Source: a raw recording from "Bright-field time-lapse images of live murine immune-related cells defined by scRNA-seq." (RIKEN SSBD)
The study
The depositors filmed single live mouse cells in bright field, then isolated each with an automated cell picker and profiled it by single-cell RNA sequencing, which gave its type. One set covers three cell lines (T cell, leukemia, hematopoietic progenitor), the other primary blood CD4+ T, CD8+ T and B cells.

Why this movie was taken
It is one of many single-cell recordings pairing label-free images with a sequencing-based type; it was not chosen for any event. This cell was typed as the hematopoietic progenitor line; the lines were apparently imaged as a mixture (inferred from the file name). Nikon Ti2-E, 20x objective, one focal plane, 30 frames 1 min apart (0 to 29 min). There is no fluorescent marker: grey level is optical contrast and depends on focus. The field is a 32 x 32 µm crop, enlarged 4x to 0.08 µm per pixel, so fine detail is limited by the original 0.32 µm pixels. The crop seems re-centred on the cell in each frame (inferred), so travel across the dish cannot be read. No treatment, stimulus or control is recorded; medium, temperature and substrate are unknown.

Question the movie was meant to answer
What do the outline, size and internal texture of a live cell of this type look like in bright field, and do they change over 29 min?

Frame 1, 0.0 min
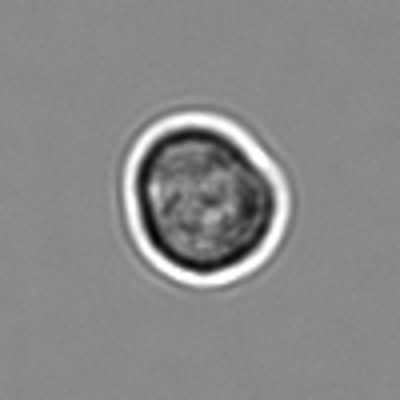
This is a single mouse hematopoietic progenitor-line cell, a suspension-type blood precursor that normally grows and divides without spreading on a surface. Its outline is set by a contractile actin-myosin cortex under the plasma membrane, which pulls the cell toward a sphere against internal pressure. Where the cortex is locally weaker, or actin polymerises against the membrane, the surface can bulge. In cells like this a large nucleus usually fills most of the volume, leaving a thin layer of organelle-rich cytoplasm. With no stimulus recorded, the movie asks how much shape and internal texture vary on their own over half an hour, in a cell whose identity was later read from its RNA.

The cell is now compact and about 11 to 12 µm across, with a smooth, unbroken edge that suggests an intact membrane. It is not quite round: one flank is flattened into a shallow dent beside a broad shoulder, so cortical tension or protrusion is probably uneven there. No thin protrusions, blebs or cleavage furrow are visible. The interior is mottled, with a darker patch beneath the shoulder, perhaps clustered organelles or a nuclear fold; without a marker, nucleus and cytoplasm cannot be separated.

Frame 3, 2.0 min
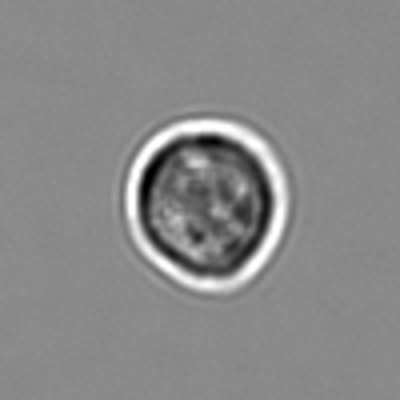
The cell is remodelling its cortex within a minute or two, without any recorded stimulus. The dent beside the shoulder flattens out by 1 min, while a small notch appears on the opposite flank; by 2 min that notch has gone too, leaving a rounder cell with one blunt, tapered end. Its projected outline widens by about 5% at 1 min and falls back by 2 min, so there is no net swelling or shrinkage and most of the change is redistribution of shape; a brief flattening, a tilt or a small focus change could give the wobble. Local shifts in actomyosin tension and actin assembly probably drive the remodelling, since cortical actin in other cells typically turns over within a few tens of seconds (PMC6080608).

The interior also rearranges: a bright patch near the edge is present at 1 and 2 min, and compact dark spots become clearer toward the tapered end. The dark patch stays on the former shoulder's side, which argues against a large in-plane rotation, but tilting or a small focus shift could explain part of the new texture.

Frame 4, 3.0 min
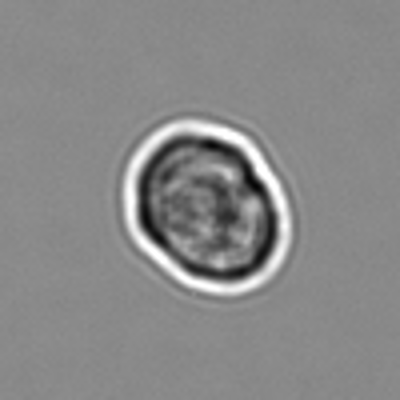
The cell breaks its near-round shape again within a minute, lengthening modestly along one axis as its flanks draw in. A sharp but shallow dent forms on the side that held the dark patch, at nearly the same place as the dent seen at 0 min, and the opposite flank flattens, while the blunt taper seen at 2 min broadens into a rounded end. Its return to that place hints at a persistently weak or contractile stretch of cortex, if the cell has not turned. Projected area rises by less than 4%, so the cell is probably redistributing cytoplasm: cortical contraction at the flanks could push it toward the ends. The dent could equally be the junction beside a new bulge, or the cell may have tilted to show a different profile.

The contents rearrange too. The compact dark spots are no longer distinct, and a curved dark band now borders a rounded, finely mottled region that could be the nucleus, though tilt or focus could produce the same change. Paired narrowing can resemble early cytokinesis, but the indentation is shallow and lopsided, and no separated chromosome masses can be identified, so cortical remodelling is the simpler reading.

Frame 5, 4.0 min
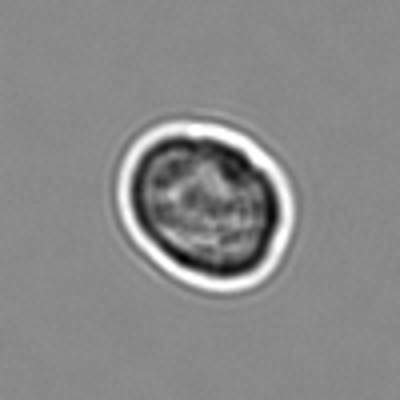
The cell holds its elongated shape for another minute, with a length-to-width ratio still near 1.24, while its cortex stays uneven on the dented side. The dent keeps its place and does not deepen clearly, and the flattened flank opposite now bows gently outward. A slight nick appears farther along the dented side, and the margin near one end flattens a little. The long axis swings by about 13° and projected size is about the same, so the cell is still redistributing its contents. A cytokinetic furrow would be expected to deepen from both flanks, so the lack of a partner indentation further weakens that reading. Probably tension has eased on one flank while small bulges or contractile patches remain on the other.

Inside, the curved dark band is gone, replaced by a dark patch beneath the dent, a paler wedge beside it and streaky mottling. The band was therefore not a stable nuclear border in this view, and my tentative nucleus at 3 min is less secure. Organelle movement, nuclear turning, or a roll of the whole cell could each explain this; one focal plane cannot separate them.

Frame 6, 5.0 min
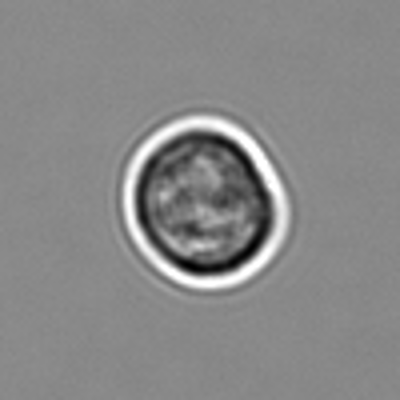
The cell rounds up again, with cortical tension probably evening out over most of its surface. The dent and nearby nick smooth away and the long axis shortens by about 1 µm, with the projected outline about 4% smaller; thickening out of the image plane could do this without volume loss, but so could tilt or a small focus change. This recovery within a minute is what an elastic, contractile cortex would produce, and the loss of the indentation argues strongly against a cytokinetic furrow. One asymmetry remains: the formerly dented flank is now nearly straight and ends in a low, blunt corner with weaker edge contrast. That corner could be a small bulge of thinner cytoplasm, or a margin slightly out of focus.

The dark patch beneath the dent has largely faded along with it, so at 4 min it may have been partly the optical shadow of the fold rather than clustered organelles. The pale wedge and a bright spot near the opposite margin stay roughly in place while dark streaks between them rearrange, which makes a large roll of the whole cell less likely over this minute.

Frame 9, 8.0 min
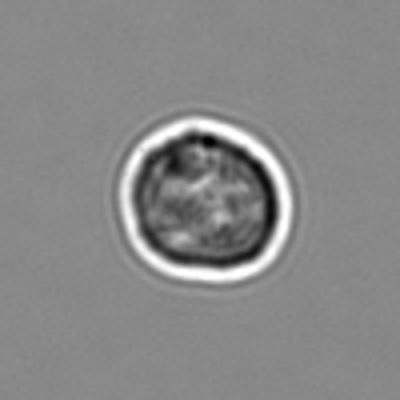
The cell keeps its cortex in motion, shifting the site of deformation rather than settling into a sphere. The blunt corner left at 5 min softens by 6 min as its edge regains contrast, so a small bulge retracted there or that margin came back into focus. The neighbouring flank is straight again at 7 min. The larger change comes in the last minute: that flank rounds out, one end of the cell rises into a low peak with nearly straight sides, and the opposite end flattens. The long axis of the slightly oval outline swings by about 35°, with little change in projected size. Tension flattening the cortex on both sides of the peak could produce this, as could actin pushing at its tip; a pressure-driven bleb would usually look rounder.

A compact dark spot and a broader dark patch now lie near the peak, perhaps organelles or a membrane fold. Much of the internal pattern, including a bright patch near the flattened end, stays put from 7 to 8 min. The axis therefore swung by reshaping of the cortex rather than by an in-plane turn of the whole cell.

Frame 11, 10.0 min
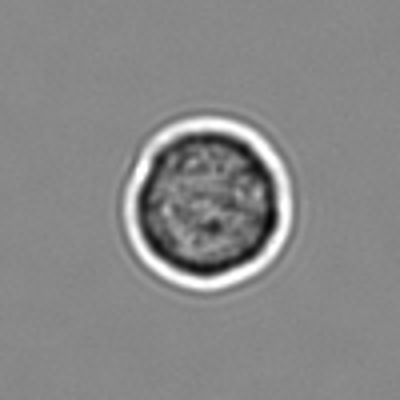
The cell pulls in the low peak within a minute, so that protrusion was short-lived and probably lost its actin support or was overcome by cortical tension. As the peak smooths into a broad arc by 9 min, the flattened end opposite bulges outward. With projected size nearly constant, this fits cytoplasm being pushed from one end to the other. By 10 min the slightly oval cell is rounder, but a small notch has appeared on one flank and the newly rounded end has drawn to a blunt point; contraction has probably moved to new sites.

The compact dark spot disappears with the peak, so a membrane fold or its optical shadow now seems likelier than an organelle there. Inside, a curved pale streak at 9 min breaks up by 10 min, when a dark spot appears nearer the cell centre and the mottling becomes finer. Organelle movement, cell tilt or a focus change could each explain this; no stable nuclear border can be followed.

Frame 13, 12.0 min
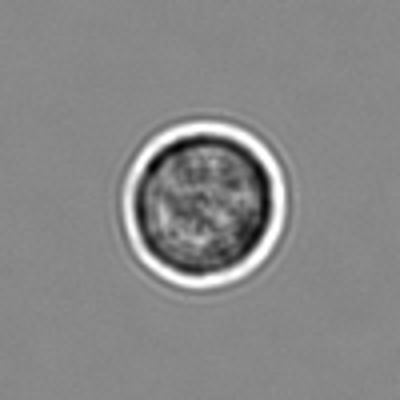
The cell's cortex evens out again, giving one of its roundest and smoothest outlines so far. The change takes two steps. By 11 min the notch has spread into a shallow dent, the flank across from it has flattened, and the blunt point has broadened. By 12 min both flanks have rounded out, leaving only a slight irregularity at the formerly pointed end. Contractile patches probably relaxed or spread, letting overall tension and internal pressure restore the curve. The notch never deepened into a furrow, so it was another short-lived deformation.

The cell's projected outline is about 4 to 5% smaller at 12 min. A flattened cell becoming more spherical could do this without losing volume, but at 10 min an equally round outline was larger, so roundness alone does not explain it; tilt or focus may contribute.

Inside, the dark spot near the centre fades by 11 min and is no longer distinct by 12 min, while a broader dark patch appears near one margin. The spot was thus not a stable landmark, though organelle movement and focal change remain indistinguishable.

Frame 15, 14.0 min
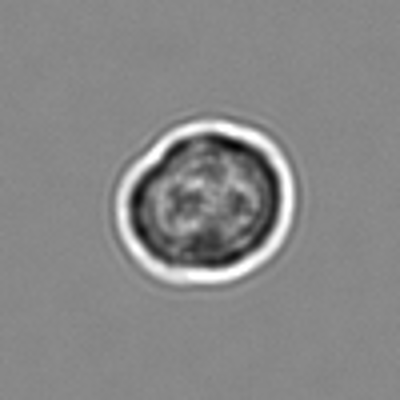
The cell breaks its round shape by pushing out a low, broad bulge on one side, which it then widens into a lobe instead of retracting as it did the earlier peak. At 13 min a notch bounds the bulge on one side, at nearly the same place as the notch of 10 to 11 min, and a straightened flank on the other. The cortex there may be repeatedly weakened or contracted, if the cell has not turned. By 14 min the straightened flank has rounded out, the notch remains as a shallow dent, and the cell is longer along the bulge's axis. Cytoplasm pushed through a locally weakened cortex could start such a bulge, with tension beside it then relaxing; actin-driven protrusion is also possible. The projected outline grows by about 4 to 5%, reversing the decrease at 12 min, so flattening or a tilt explains it without added volume.

Inside, the contents shift from fine mottling to two dark patches within paler surroundings, plus another near one margin. The pair might be nucleoli or organelle clusters. They are not evidence of separated chromosomes, since the dent is one-sided and does not lie between them as a paired furrow.

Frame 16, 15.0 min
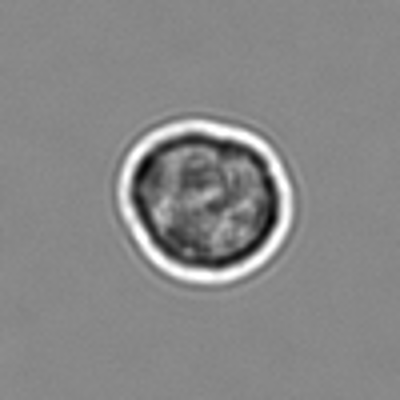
The cell either absorbs the lobe into a rounder body or turns part of the way round within a minute; the outline alone does not decide between them. The lobe is no longer distinct, so it was not a lasting protrusion. The dent beside it fills out into a smooth shoulder, the flank on the lobe's far side straightens, and overall projected size barely changes. A new shallow dent, with a small nick beyond it, now lies only about 50° farther round the margin. If the contractile patch at the old dent relaxed while tension drew in the lobe, cytoplasm could have moved into the shoulder while another patch tightened nearby. But a turn of about 50° in the image plane would carry most of the old outline onto the new one, dent included. The contents do not clearly follow such a turn, so reshaping, with or without some rolling, remains at least as likely.

The two dark patches do not persist as a recognisable pair. A broad patch, a compact spot near the centre and a bright streak between them now stand out. This weakens the nucleoli reading at 14 min, although tilt or refocusing could hide stable structures, and no division furrow is developing.

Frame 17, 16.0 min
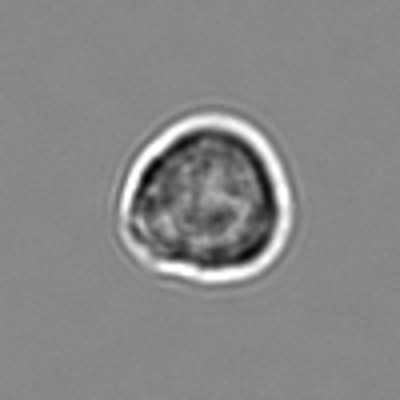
The cell pushes out a new low, broad bulge from the flank that was nearly straight at 15 min, while the shallow dent and nick on the opposite shoulder smooth into a continuous curve. The bulge makes the outline a rounded triangle, bounded on one side by a small step in the margin and on the other by a newly flattened flank. With little change in projected size, cytoplasm has probably shifted toward a locally weakened cortex as tension changed elsewhere.

The bulge's edge has weaker contrast than the rest, with fine streaks running parallel just inside it. It may therefore be thinner cytoplasm, as in an actin-rich ruffle, or a bleb with remnants of the old cortex behind it; local defocus could look similar.

The central bright streak has gone, and a dark patch bordered by a pale arc now lies off-centre. The pale patch beside the bulge stays roughly in place, which argues against a large in-plane turn.

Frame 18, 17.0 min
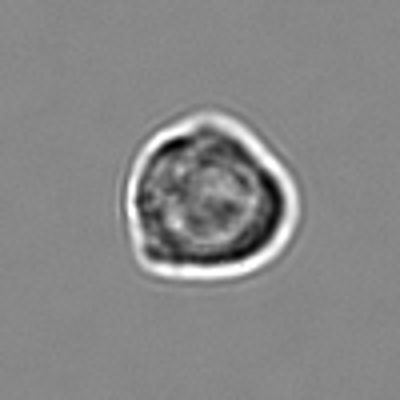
The cell now carries two protrusive sites at once: the bulge from 16 min narrows into a blunt corner while a new low peak rises on another part of the margin. The step beside the old bulge fills out into a smooth curve, and the fine streaks behind its edge are no longer distinct, so cortex has probably re-formed there or that margin has come back into focus. Next to the new peak, a once-rounded flank straightens and dips slightly, which suggests local contraction pushing cytoplasm toward the corners. The peak has weak edge contrast and so may be thin, perhaps actin-driven, but a small bleb remains possible.

Inside, the pale arc now outlines much of a rounded region 6 to 7 µm across, with the off-centre dark patch still within it. This is the best nucleus candidate so far, and the patch could be a nucleolus. The pale patch beside it also persists, so the outline changed without a large in-plane turn.

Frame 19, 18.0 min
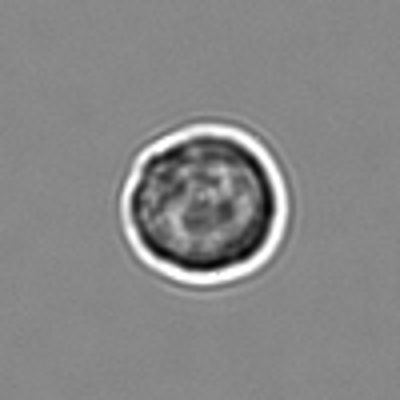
The cell pulls in both protrusive sites within a minute and returns to a nearly round outline, so neither the blunt corner nor the low peak became a lasting protrusion. The flank that had dipped beside the peak rounds out too, probably as local contraction relaxed and tension evened out around the cortex. The projected outline shrinks slightly while edge contrast becomes strong and even, which fits thin margins being drawn into a more spherical body without volume loss, though refocusing could add to both. Rounding is incomplete: a shallow dent now lies on a flank that was smoothly curved at 17 min, and the side opposite the former peak bows out slightly.

Inside, the nucleus candidate is only partly supported. Its pale border persists along the lower part and sides but breaks up toward the former peak, where mottling is coarser. The dark patch within it and the pale patch beside it stay roughly in place, so a large in-plane turn is unlikely.

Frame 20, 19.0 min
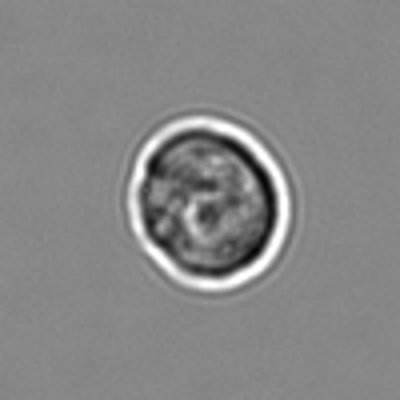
The cell gives up its near-round shape within a minute and becomes a modest oval, its projected outline about 4% larger. The shallow dent from 18 min stays in place as a slight kink, while the shoulder beside it bows outward. Two opposing flanks meanwhile straighten. Cortical tension has probably risen along those flanks and eased at the shoulder, pushing cytoplasm toward the ends, although a tilt could also show a longer and larger profile. The flattened flanks do not pinch inward, so this is no cytokinetic furrow.

Inside, part of the pale border persists but is now a brighter, tighter arc around a compact dark patch, enclosing only about 3 to 4 µm. That is smaller than the nucleus I proposed at 17 min, so the earlier outline is not confirmed; the arc could be a nuclear fold, the surround of a nucleolus or a cluster of organelles, at a slightly different focus. Coarser dark and pale patches now lie near the kinked flank, possibly organelle-rich cytoplasm.

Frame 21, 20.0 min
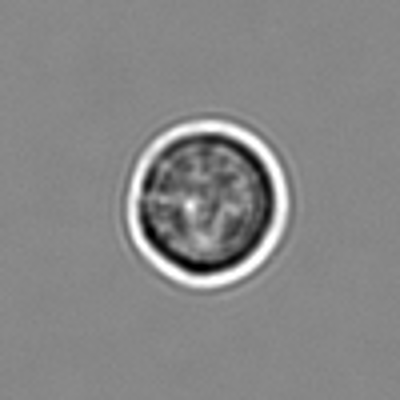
The cell rounds up again within a minute, drawing in the long axis of its 19 min oval while its width stays about the same. The kink smooths away and one of the two straightened flanks curves outward, so the uneven tension that probably stretched the cell has largely evened out. The other flank stays fairly straight and meets its neighbour at a blunt corner, which suggests the cortex there has not fully relaxed. The projected outline is about 5% smaller and the dark inner rim more continuous. A more spherical cell of unchanged volume could look like this, but similarly round outlines at 10 and 13 min were larger, so a small focus change or tilt probably contributes.

Inside, the tight pale arc breaks up into a compact bright spot and two pale limbs that converge toward the blunt corner, and the dark patch it surrounded is no longer distinct. The arc was therefore not a stable nuclear or nucleolar border in this view. The spot lies near the arc's brightest part, so it could be a refractile granule or vesicle, or the same structure at another focus or tilt.

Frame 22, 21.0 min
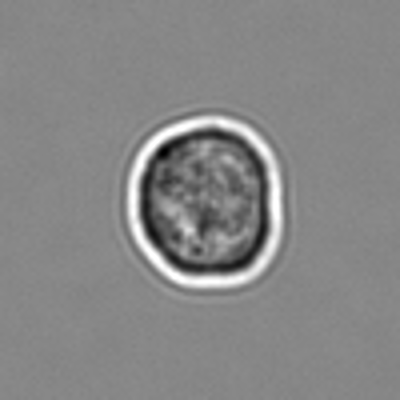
The cell goes from near-round to a rounded polygon within a minute, so the evening-out of tension at 20 min was again brief. One smoothly curved flank flattens and dips slightly, while the blunt corner broadens into a flat end and a low peak rises at the opposite end. The cell becomes about 0.5 µm longer and 0.3 µm narrower, and its projected outline regains the 5% lost at 20 min, so it may have flattened a little, tilted or shifted in focus as well as changed shape. Contraction along the dipped flank probably pushes cytoplasm toward the ends, while several cortical patches tighten separately. The dip is shallow and has no partner across the cell, so it does not suggest a cytokinetic furrow.

Inside, the bright spot and converging pale limbs give way to a broader pale streak, whose brightest part lies about 2 µm nearer the flat end. The granule may have moved there, but tilt or refocusing could produce the same change. Two compact dark spots now stand out near that end, perhaps organelles or vesicles, and no nuclear border can be traced.

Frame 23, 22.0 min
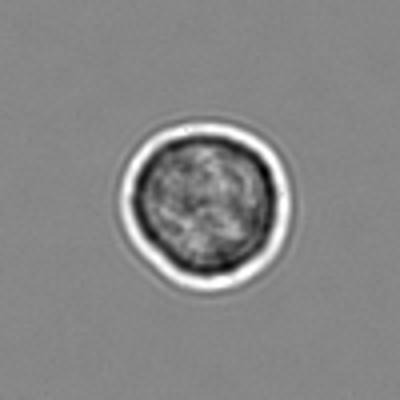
The cell relaxes the dipped flank and rounds up again within a minute, becoming wider across its former short axis and slightly shorter along the long one. The low peak spreads into a broad arc. Cytoplasm has probably flowed back as contraction along that flank eased, with little clear change in projected size. The tension has moved rather than vanished: the flat end now draws to a blunt point between one nearly straight flank and one with a slight dent, much like the taper seen at 2 min. The dent is shallow and one-sided, so it does not suggest a cytokinetic furrow.

Inside, the two compact dark spots are no longer distinct, so they were not stable landmarks, and the pale streak breaks into several patches. Fine streaks run parallel to the margin beside the blunt end. They resemble those at 16 min and could be folded or re-forming cortex, but optical fringes from a tilted edge would look similar. No nuclear border can be traced.

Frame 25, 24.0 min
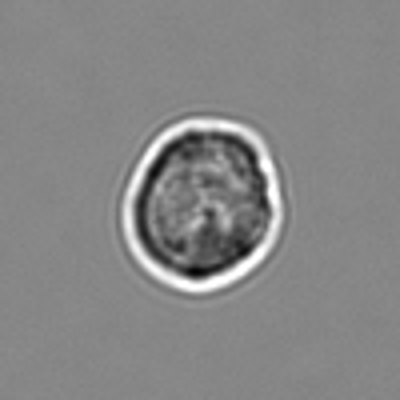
The cell moves its cortical deformation to new sites twice in two minutes, ending as a blunt, elongated oval with little change in projected size. By 23 min a shoulder that was smoothly curved sinks into a dent, and the margin beside it bulges, so contraction at the dent probably pushed cytoplasm into the neighbouring cortex. By 24 min the dent has opened out and the bulge has been drawn in, leaving a flattened flank with small nicks and a thinner dark rim. The opposite flank straightens, and the long axis swings by nearly 90°: the cell loses about 1.2 µm along its 23 min length and gains as much across it. The contents do not turn with the axis, so cortical reshaping explains this better than a whole-cell turn. The nicks may be wrinkled cortex left as the bulge retracted, or the old dent spreading along the margin. The flanks do not pinch inward together, so no division furrow is forming.

The fine streaks beside the blunt end last until 23 min but are indistinct at 24 min. Long pale streaks inside give way to a compact dark spot between two pale limbs, possibly a nuclear fold or organelles. Tilt or refocusing remains possible, and no nuclear border can be traced.

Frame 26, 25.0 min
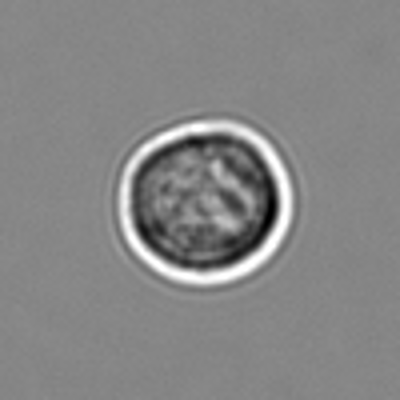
The cell rounds up only part of the way within a minute. It draws in about 0.8 µm along its long axis and widens by about 1.2 µm across it, so it passes through rounder and becomes a milder oval with its long axis swung by about 60°. Projected size changes by only about 3%. The nicked flank becomes a smooth curve with a strong dark rim, so its wrinkles were short-lived; the cortex there has probably been smoothed by internal pressure as tension evened out, or come back into focus. The blunt end broadens, while another shoulder flattens and dips slightly, probably a new site of contraction. The dip is one-sided, so it gives no sign of a division furrow.

Inside, the compact dark spot between two pale limbs gives way to an elongated dark patch flanked by pale bands and angled toward the smoothed flank. This could be the same fold or organelle group turned in plane. A dark patch and pale streak near another margin stay roughly in place, however, so the whole cell probably did not turn rigidly. Nuclear turning, tilt or refocusing remain possible.

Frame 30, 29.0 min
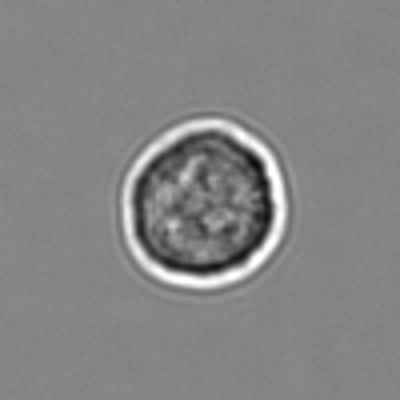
The cell ends the recording as active as it began, making one more dent and one more bulge. The dent forms on a smooth flank by 26 min and opens into a flattened margin by 27 min, as the cell becomes oval. By 28 min a broad lobe rises elsewhere between two dips in the cortex. Its weaker edge contrast suggests thin cytoplasm, from a bleb or actin-driven protrusion. The dips flank the lobe rather than the cell's middle, and by 29 min the lobe has sunk to a low peak with one dip nearly gone, so this was not cytokinesis.

The elongated dark patch survives to 26 min but is lost by 27 min; a dark, granular cluster near one shoulder at 28 min is equally brief. Organelle movement, tilt or refocusing could explain both.

Over 29 min the outline and texture changed repeatedly while projected size stayed nearly constant. This fits a cortex whose tension keeps shifting; no division or stable nuclear border was seen.

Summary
This blood-progenitor cell is probably shaped by a contractile actin-myosin cortex working against internal pressure. Where tension rises, the surface flattens or dents, and where the cortex weakens or actin pushes, it bulges. The cell repeatedly left and regained a near-round form, by small amounts: the margin rarely strayed more than 0.8 µm from a circle, and most clear dents were only about 0.1 to 0.3 µm deep. A dent present at 0 min was gone by 1 min, returned at nearly the same place at 3 min and had smoothed by 5 min. A low peak at 8 min was pulled in by 9 min. A bulge begun at 13 min widened into a lobe at 14 min and was no longer distinct at 15 min. Another bulge, at 16 min, became one of two protrusive sites at 17 min, and both were gone by 18 min. Rounder outlines at 10, 12, 20 and 22 min were each followed by new deformation, and a lobe at 28 min sank by 29 min. Projected area stayed between 97 and 105 µm² without a trend, so cytoplasm was mainly redistributed. Internal texture also changed, but tilt and focus cannot be excluded. No division furrow, sustained blebbing or lysis was seen.

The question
The movie answers the question partly. This cell is compact, averaging about 11.4 µm across, with a continuous margin and finely to coarsely mottled contents. Its outline clearly changes: indented at 0 min, peaked at 8 min, a rounded triangle at 16 min, near-round at 20 min and slightly angular at 29 min. Its projected size varies by a few per cent from minute to minute, though volume was not measured. Some texture persists for a minute while the outline changes, as from 7 to 8 and 17 to 18 min, so those deformations were not whole-cell turns; at other steps almost nothing matches. The bright fringe at the margin also thins by about a fifth over the movie, probably a slow focus drift, so gradual texture change cannot be credited to the cell. One focal plane cannot separate organelle or nuclear movement from tilt or refocusing, and no stable nucleus can be traced. This cell is not a safe guide to its line: three other recorded cells of the line push out large lobes or blebs, one reaching about twice as long as wide, whereas this one never exceeded about 1.25.

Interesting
First, most dents and bulges lasted only one to three minutes. Many reappeared elsewhere, but some returned to nearly the same place, as at 0 and 3 min and at 10 to 11 and 13 to 14 min. This could reflect cycles of cortical contraction; in mouse embryo cells, contraction waves travel round the cortex with periods of 80 to 150 seconds (PMC8982894), too fast to follow at one frame per minute. I am confident of the shape changes but not of their mechanism, or of whether sites are fixed or travelling. Imaging labelled actin and myosin every few seconds, with and without myosin inhibition, would test it, using vehicle controls for handling stress.

Second, the bulge at 16 min had a weak-contrast edge with fine streaks just inside. It could be a bleb with old cortex behind it, or a thin actin ruffle; confidence is low because defocus could look similar. Membrane and actin labels in confocal stacks would separate these: a new bleb should start with little cortical actin, a ruffle with plenty.

Third, a blunt tapered end recurs on roughly the same side, as at 0, 20 and 22 min. This could mark weak polarity, like the rear of a migrating leukocyte, or be chance. Confidence is very low, because the cell may turn. Uncropped tracking with a polarity marker, such as labelled ezrin or the centrosome, would show whether the taper follows a fixed axis or the direction of movement.

